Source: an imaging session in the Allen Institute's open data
# First day with a one-neuron interface: after-drinking cells in motor cortex start firing before the drink too

A mouse in its first training session had to make one neuron in motor cortex fire in order to get water. The chosen neuron turned out to fire mostly at the wrong time. Its longest bouts of activity came about two seconds after the water, when they earned nothing and delayed the next trial. It shared this habit with some sixty other cells.

Over twenty minutes the success rate hardly moved, but the activity leading up to water changed twice. First the chosen neuron's activity just before reward nearly doubled. Then, in the second half of the session, its after-drinking partners began to fire before the reward too. A pattern the cortex already produced had appeared at a new moment, perhaps because the mouse was moving differently.

## The circuit and the task

Layer 2/3 of motor cortex combines input from sensory cortex, frontal cortex and thalamus, and feeds the deeper neurons that command movement. Here 352 of its active excitatory neurons were imaged 150 µm below the surface of primary motor cortex in a six-month-old male mouse. They carried the calcium indicator GCaMP8s, whose brightness stands in for firing. Activity is given as fractional brightening (ΔF/F) or in units of each cell's own standard deviation (SD).

The brightness of one cell, the conditioned neuron, drove a motorised water spout with a delay of about half a second. Each trial began with the spout withdrawn and a sound cue. If the neuron brought the spout within reach in ten seconds, a lick released water. A rewarded trial could not end until the neuron had fallen quiet, and the next cue came about 1.5 s later.

The mouse succeeded on 75 of 93 trials. The experimenter lengthened water delivery by a quarter at trial 48, and near trial 61 cut the spout's sensitivity to the neuron by 44%. A few minutes of rest were recorded before and after.

Other work with this task shows that mice usually improve within tens of trials, that the conditioned neuron changes more than most of its neighbours, and that local connections change too (Daie et al., 2026, preprint). The measurements below come from this one session.

## 1. The conditioned neuron fires mostly after it has been paid

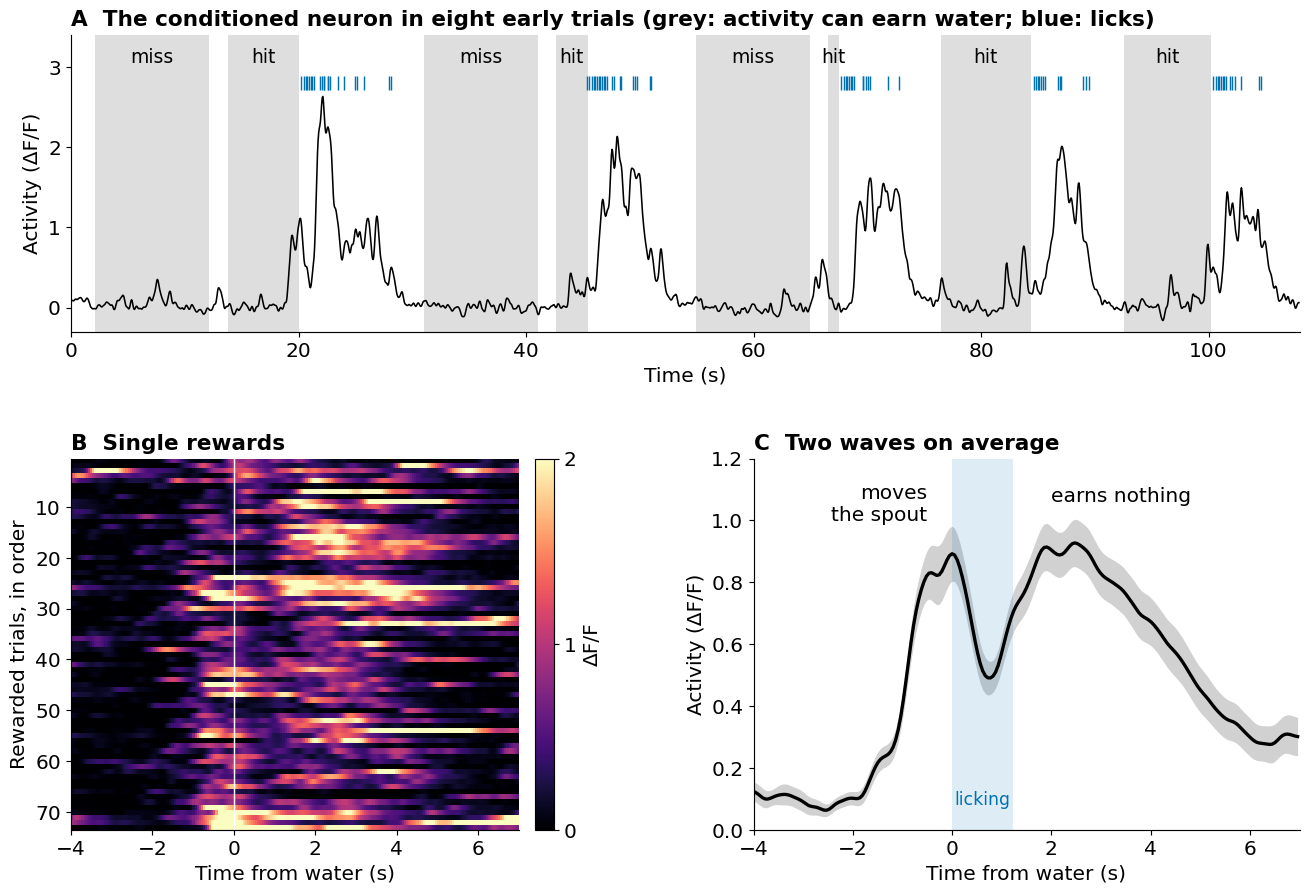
The periods when the neuron could earn water took up 44% of the session but held only 14% of its activity. The periods from spout arrival to the end of the trial took up 43% and held 80%. The rules guarantee some of this imbalance, because a good burst ends the earning period. They do not explain the shape of what followed.

The neuron produced two separate waves. The first brought the spout in and reached 0.86 ΔF/F around the moment of water. Activity then sank to 0.50 during the main bout of licking, which typically lasted 1.2 s. A second, broader wave of 0.89 peaked about 2.5 s after the water. Activity from the start of this second wave onward made up 65% of the neuron's total.

The second wave was no echo of the first: their sizes were unrelated from trial to trial (correlation 0.07). It was still present on the 26 trials with no licks at that time (0.74) and on the 28 trials in which the brain moved least (0.79).

It was also costly. A rewarded trial could have closed under three seconds after the water, but the neuron held it open for a median of 5.7 s, and for 45 s after the very first reward. These delays consumed more than four of the twenty minutes.

The likely explanation is that this cell already had a job, tied to something the mouse does as it finishes a drink. Swallowing, moving the paws and settling the body are all candidates, but no video was available to choose among them.

## 2. Each drink sets off a relay through half the population

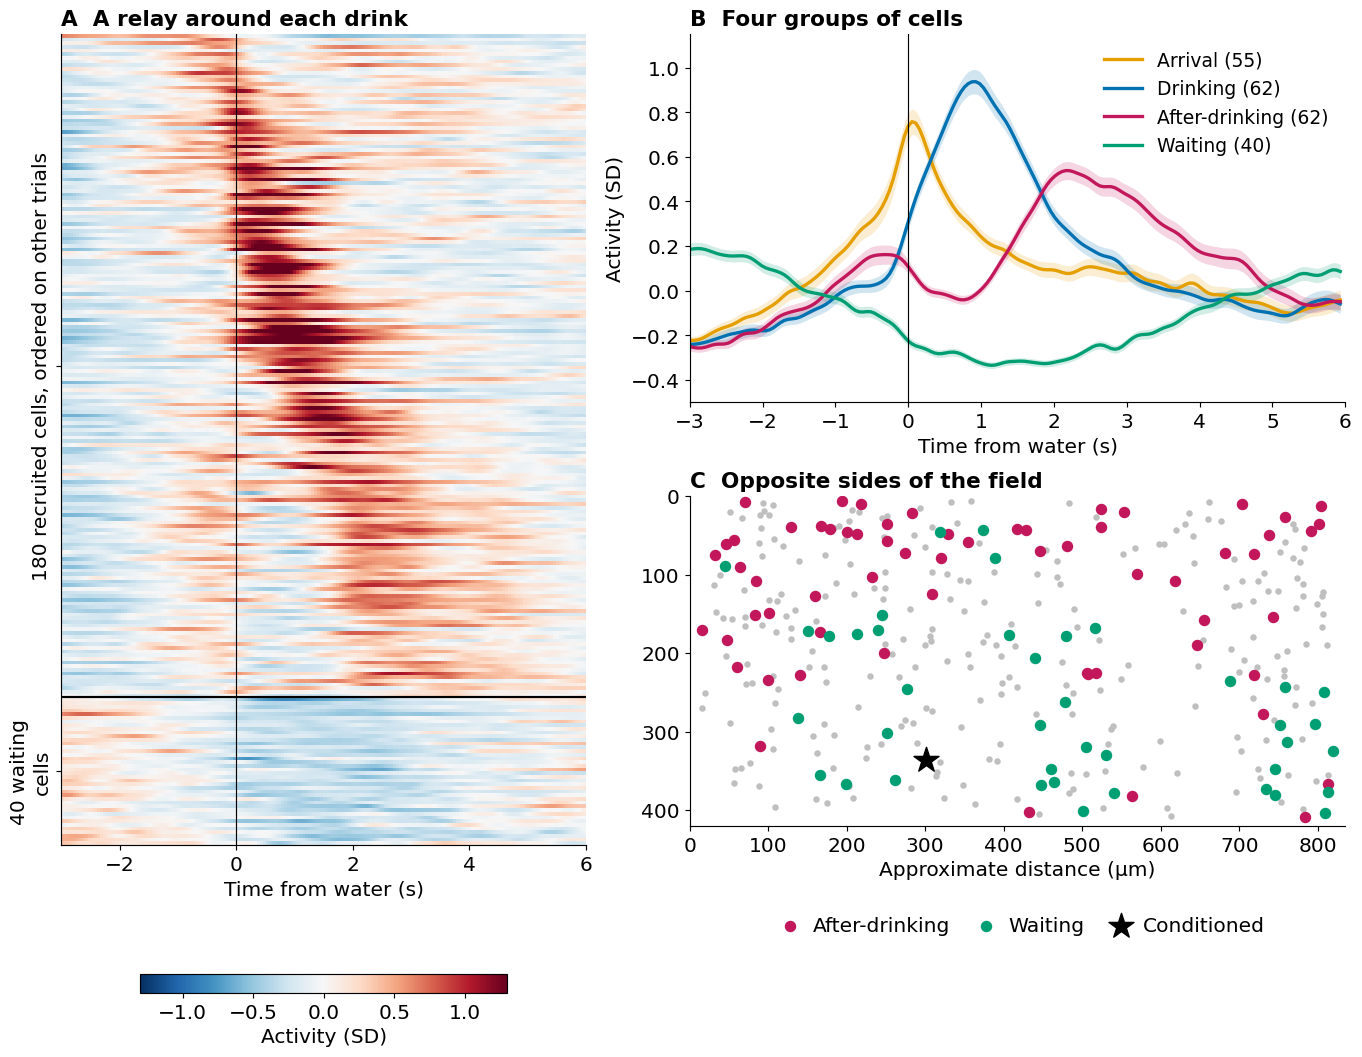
Of the 352 cells, 180 (51%) were reliably recruited between one second before the water and four seconds after it; about four would pass by chance. Each had a preferred moment, which repeated between alternate trials to within a median of 0.15 s (rank correlation of the order, 0.71). The order was much less stable between the two halves of the session (about 0.3): 48 cells came to peak more than a second earlier, and only seven that much later.

The sequence is continuous, but it helps to cut it into three. Fifty-five **arrival cells** peaked as the spout came in and the tongue first touched it. Sixty-two **drinking cells** peaked between 0.4 and 1.6 s after the water. Sixty-two **after-drinking cells**, besides the conditioned neuron, peaked later still. As a group these last cells had the same outline as the conditioned neuron: a rise before water, a dip during licking and a large late wave.

The mouse also made 91 brief returns to the spout, typically of two licks, that released no water. These raised the arrival cells as much as a rewarded first lick did, by about 0.4 SD, but the relay then died out. Drinking cells flickered and were back at their average within a second, against 0.9 SD after water, and no after-drinking wave followed. The later stages may need water or sustained licking, although these returns typically came only four seconds after a drink, while the previous wave was still fading.

The late wave was only loosely tied to the last lick. Between short and long bouts, the end of licking moved by 0.9 s, while the wave's onset moved by 0.3 s. It seems to follow a stage of consumption that starts with the water, more than the stopping of the tongue.

Movement-related activity is known to be widespread in the mouse brain and especially strong in motor regions (Wang et al., 2025). The relay probably reflects a chain of mouth and body movements and their sensory feedback. Nothing here requires a signal of reward value.

## 3. The cortex is quietest when it is supposed to be working

Most cells were sparsely active. The median cell produced 2.9 calcium events per minute, and eight in ten produced between 0.9 and 8.1. A typical event reached 0.7 ΔF/F and lasted 0.7 s at half height. The busiest tenth of the cells supplied 28% of all events. Even a member of the relay had a detectable event on only about half of the rewards, so each drink drew a different sample of cells. The conditioned neuron was the third busiest, at 16 events per minute; experimenters deliberately pick active cells for this task.

While the mouse waited for the spout, 2.6% of cells were active at any instant. In the 3.5 s after water, 8.2% were.

Forty **waiting cells** (11%) ran against this tide, with 4.7 events per minute during the wait and 1.1 after water. They are a cautious count, because their drop shows even before the glow of surrounding fibres is subtracted. After subtraction, 89 cells qualified.

The layer thus alternated between a quiet state with its own small cast and an active state that recruited many more cells. A plausible mechanism is that the input accompanying movement also drives local inhibitory neurons, which silence the waiting cells. Inhibitory neurons were not recorded.

## 4. A flat success rate hides a change in the conditioned neuron

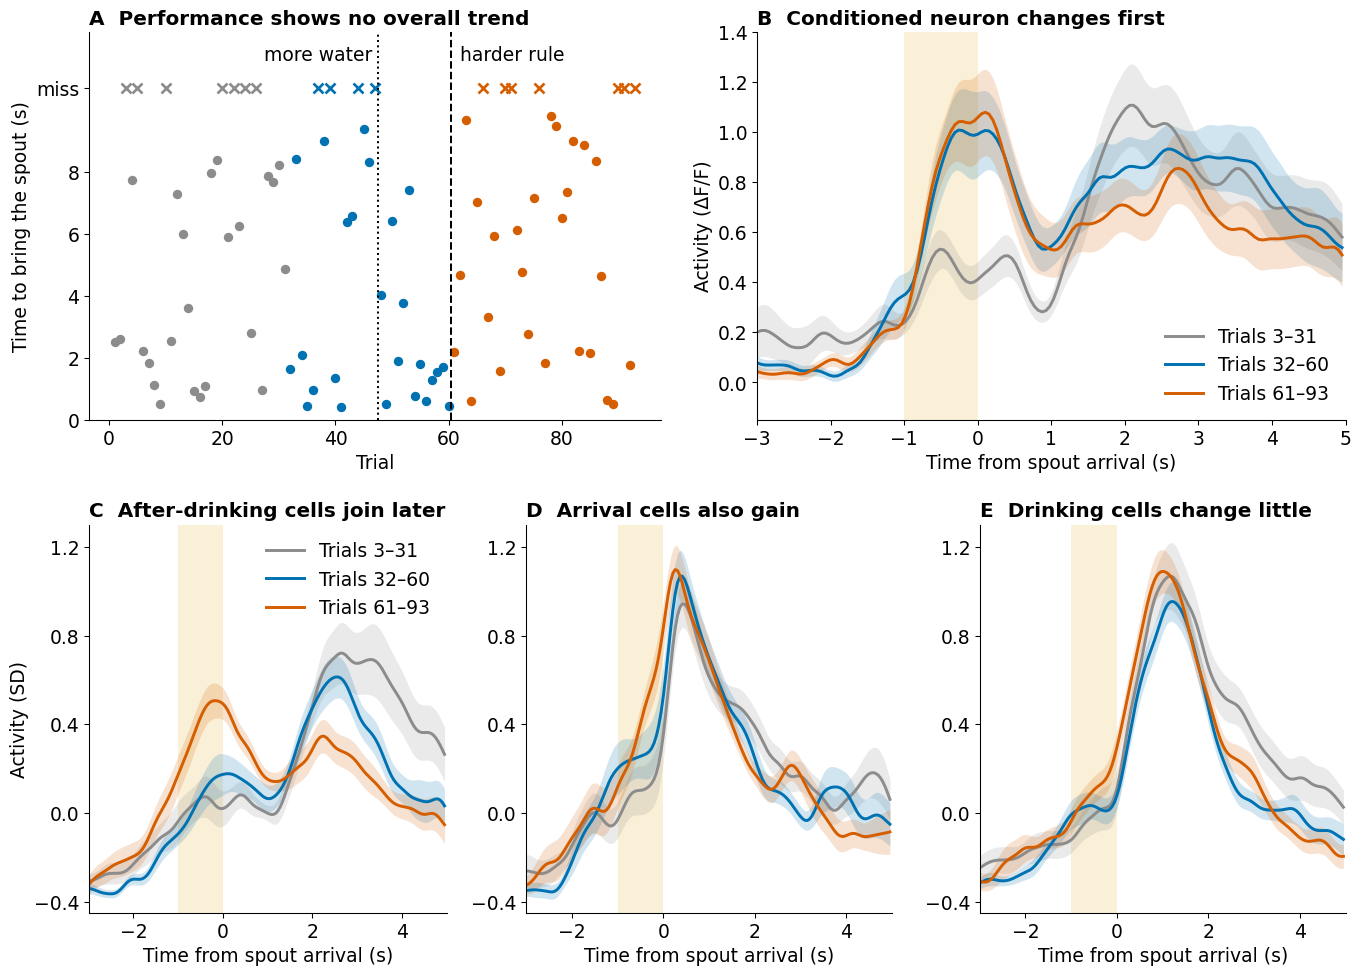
Across the early, middle and late thirds of the session the mouse succeeded on 76%, 86% and 79% of trials, the last under the harder rule. Time to success showed no overall trend either.

Many early successes, however, were cheap. The threshold for moving the spout lay so close to the neuron's resting brightness that noise and background glow crossed it a quarter of the time. In the early third, an estimated 43% of the drive to the spout came while the neuron was essentially silent. Eight of 22 early successes involved no burst at all, counting a burst as a rise above 0.5 ΔF/F. This free help weakened only slightly in the middle third, as resting brightness drifted down, and more than halved under the harder rule. Only one of the remaining 51 successes came without a burst.

The neuron's activity in the last second before spout arrival rose from 0.42 ΔF/F in the early third to 0.77 in the middle third (p = 0.01), and stayed at 0.79. About half of this rise reflects the loss of burst-free successes: early successes with a burst averaged 0.58, not reliably below later ones. The firmer change is that bursts came sooner when all trials were counted, misses included: 5.6, 13.5 and 9.8 per minute of waiting in the three thirds (early against later, p = 0.02).

The best stretch, 18 successes in a row, began exactly when the water was increased, so motivation may explain it. The neuron's pre-reward activity rose earlier, already averaging 0.80 in trials 32 to 47.

The change was not confined to this cell. Pre-reward activity rose significantly over the session in 24 cells and fell in two, and the conditioned neuron's gain ranked sixteenth of 352. Nor did it carry over into rest, when the neuron produced 20 events per minute before training and 18 afterwards. This points to a change in when the cell receives input, more than a lasting rise in its excitability.

## 5. The after-drinking cells start firing before the drink

The early third alone identifies 42 after-drinking cells, which can then be followed through trials that played no part in choosing them. In the second before spout arrival they averaged 0.06 SD in the early third and 0.05 in the middle third. In the late third they reached 0.41, and 37 of the 42 had increased. Their late wave shrank meanwhile, partly because they were chosen for its early size.

They were not alone. Eighteen arrival cells chosen the same way gained about as much, but started sooner (0.10, 0.27 and 0.40). Drinking cells moved much less, from 0.02 to 0.11.

Across the whole population, the pre-reward pattern came to resemble the after-drinking pattern of the early trials, with the correlation rising from 0.16 in the middle third to 0.47 in the late third. Its resemblance to the drinking pattern stayed near zero (0.10, then 0.05). The change was therefore more selective than a uniform rise in activity.

Brain motion before spout arrival roughly doubled over the session, a sign that the mouse was moving more. Motion and the conditioned neuron's burst size accounted for about a third of the after-drinking cells' gain. The recruitment survived full subtraction of the background glow, and was already visible around the onset of the burst. Counting misses as well as successes, the group switched on 9.7 times per minute of waiting in the late third, against 3.6 before (p = 0.007).

This partnership existed before training. During the preceding rest, the same cells correlated with the conditioned neuron at 0.13 on average, against 0.08 for arrival cells and 0.03 for drinking cells. Across the population, a cell's resting correlation with the conditioned neuron predicted how much pre-reward activity it would gain (rank correlation 0.33).

Monkeys learning a new interface mapping over a short period largely reuse activity patterns they already possess (Golub et al., 2018). Something similar may have happened here. My guess is that the mouse began to make, while waiting, a movement that it had previously made after drinking, and so drove the conditioned neuron together with its usual partners. It may also have learned to anticipate the approaching spout.

Two cautions apply. The recruitment cannot be credited to the harder rule alone, because it had begun once the water was increased (−0.12 SD in trials 32 to 47, then 0.22 in trials 48 to 60). And it brought no visible benefit: the late third was slower than the middle third, under a rule that was also stricter.

## 6. The fastest successes begin before the cue

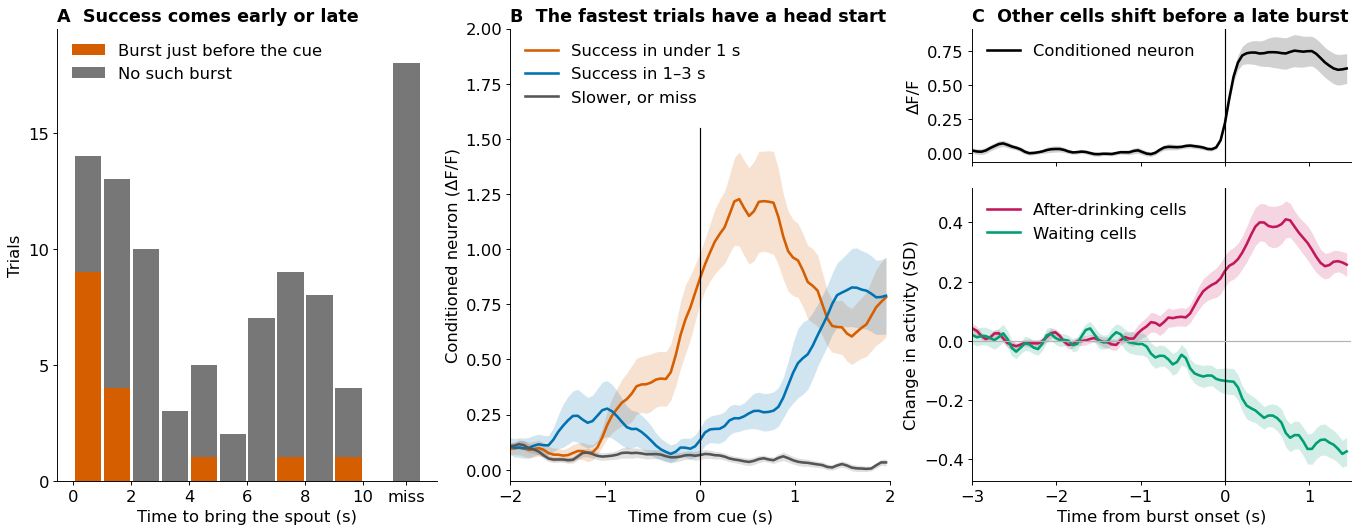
Thirty-seven successes took less than three seconds, only ten took three to six, and 28 took six to ten. For a trial still under way, the chance of success per second was 0.17, 0.07 and 0.23 in those intervals, which is not a constant rate (p = 0.002).

Many fast trials had a head start. The conditioned neuron was already bursting during the 1.5 s before the cue on 13 of the 37 fast trials, including nine of the 14 won within a second, but on only three of the other 56. Bursts that began after the cue came at a fairly even rate: 0.12, 0.10 and 0.16 per second in the same intervals (p = 0.4). The late cluster of successes probably owes something to small spout movements adding up during the wait.

Before the cue, the rest of the population ranked a fast trial above a slower one 67% of the time on held-out trials, barely beyond the 64% that shuffled data reached one time in twenty. Without the head-start trials this fell to about 55%, close to chance.

Misses looked like slow successes whose burst never came. The two were indistinguishable from one to four seconds after the cue, and 17 of the 18 misses contained no burst.

When a late burst did come, other cells moved first. In the half second before 35 such bursts, after-drinking cells had already risen by 0.15 SD and drinking cells by 0.11. Waiting cells had fallen by 0.11, although this early fall appears only after background subtraction. The spout arrived about a second after burst onset.

Small spout movements may contribute, since the lead was weaker and not significant when none preceded the burst. At rest, after-drinking cells led by a similar 0.14 SD after training (29 bursts), but not at all before it (26 bursts). During the task, the conditioned neuron seems to join a wider change of state that has already begun. Perhaps the mouse stirs largely on its own schedule, and wins fastest when it happens to be stirring as the cue sounds.

## 7. The neuron's partners are not its neighbours

Distance said little about which cells fired together. Pairs about 30 to 60 µm apart correlated at 0.031 on average, and pairs more than 400 µm apart at 0.018. The conditioned neuron's twenty strongest partners, with correlations of 0.34 to 0.54, lay a median of about 320 µm away, no nearer than cells in general (290 µm). These distances are scaled to the size of the cell bodies; the recorded image scale would double them.

Nearness to the conditioned neuron also failed to predict which cells gained pre-reward activity (correlation −0.03). This differs from the tendency for nearby cells to change more that Daie and colleagues found across many sessions.

There was nevertheless a coarse map, visible in the second figure. After-drinking cells made up 24% of the cells in one half of the field and 9% in the other. Waiting cells leaned the opposite way, at 6% and 18%, while drinking cells were spread evenly. The conditioned neuron sat in the half where its own kind was scarce.

The field may straddle territories devoted to different body parts, or a tilted imaging plane may have sampled slightly different depths. In either case, shared input spread over hundreds of micrometres is a more likely source of these partnerships than connections between immediate neighbours.

## What this session adds

The interface listened to one neuron, but that neuron came with a prior role and a scattered set of partners. Its reward-earning bursts came more readily, its partners later joined them, and its costly after-drinking wave persisted throughout (0.97 ΔF/F early, 0.81 late). A success rate alone would have shown none of this.

This is one mouse, noted by the experimenter as stressed, on a day when the reward and the rule both changed. The recording shows which cells changed their timing. Whether synapses in motor cortex changed, or the mouse simply found a useful movement, remains open.

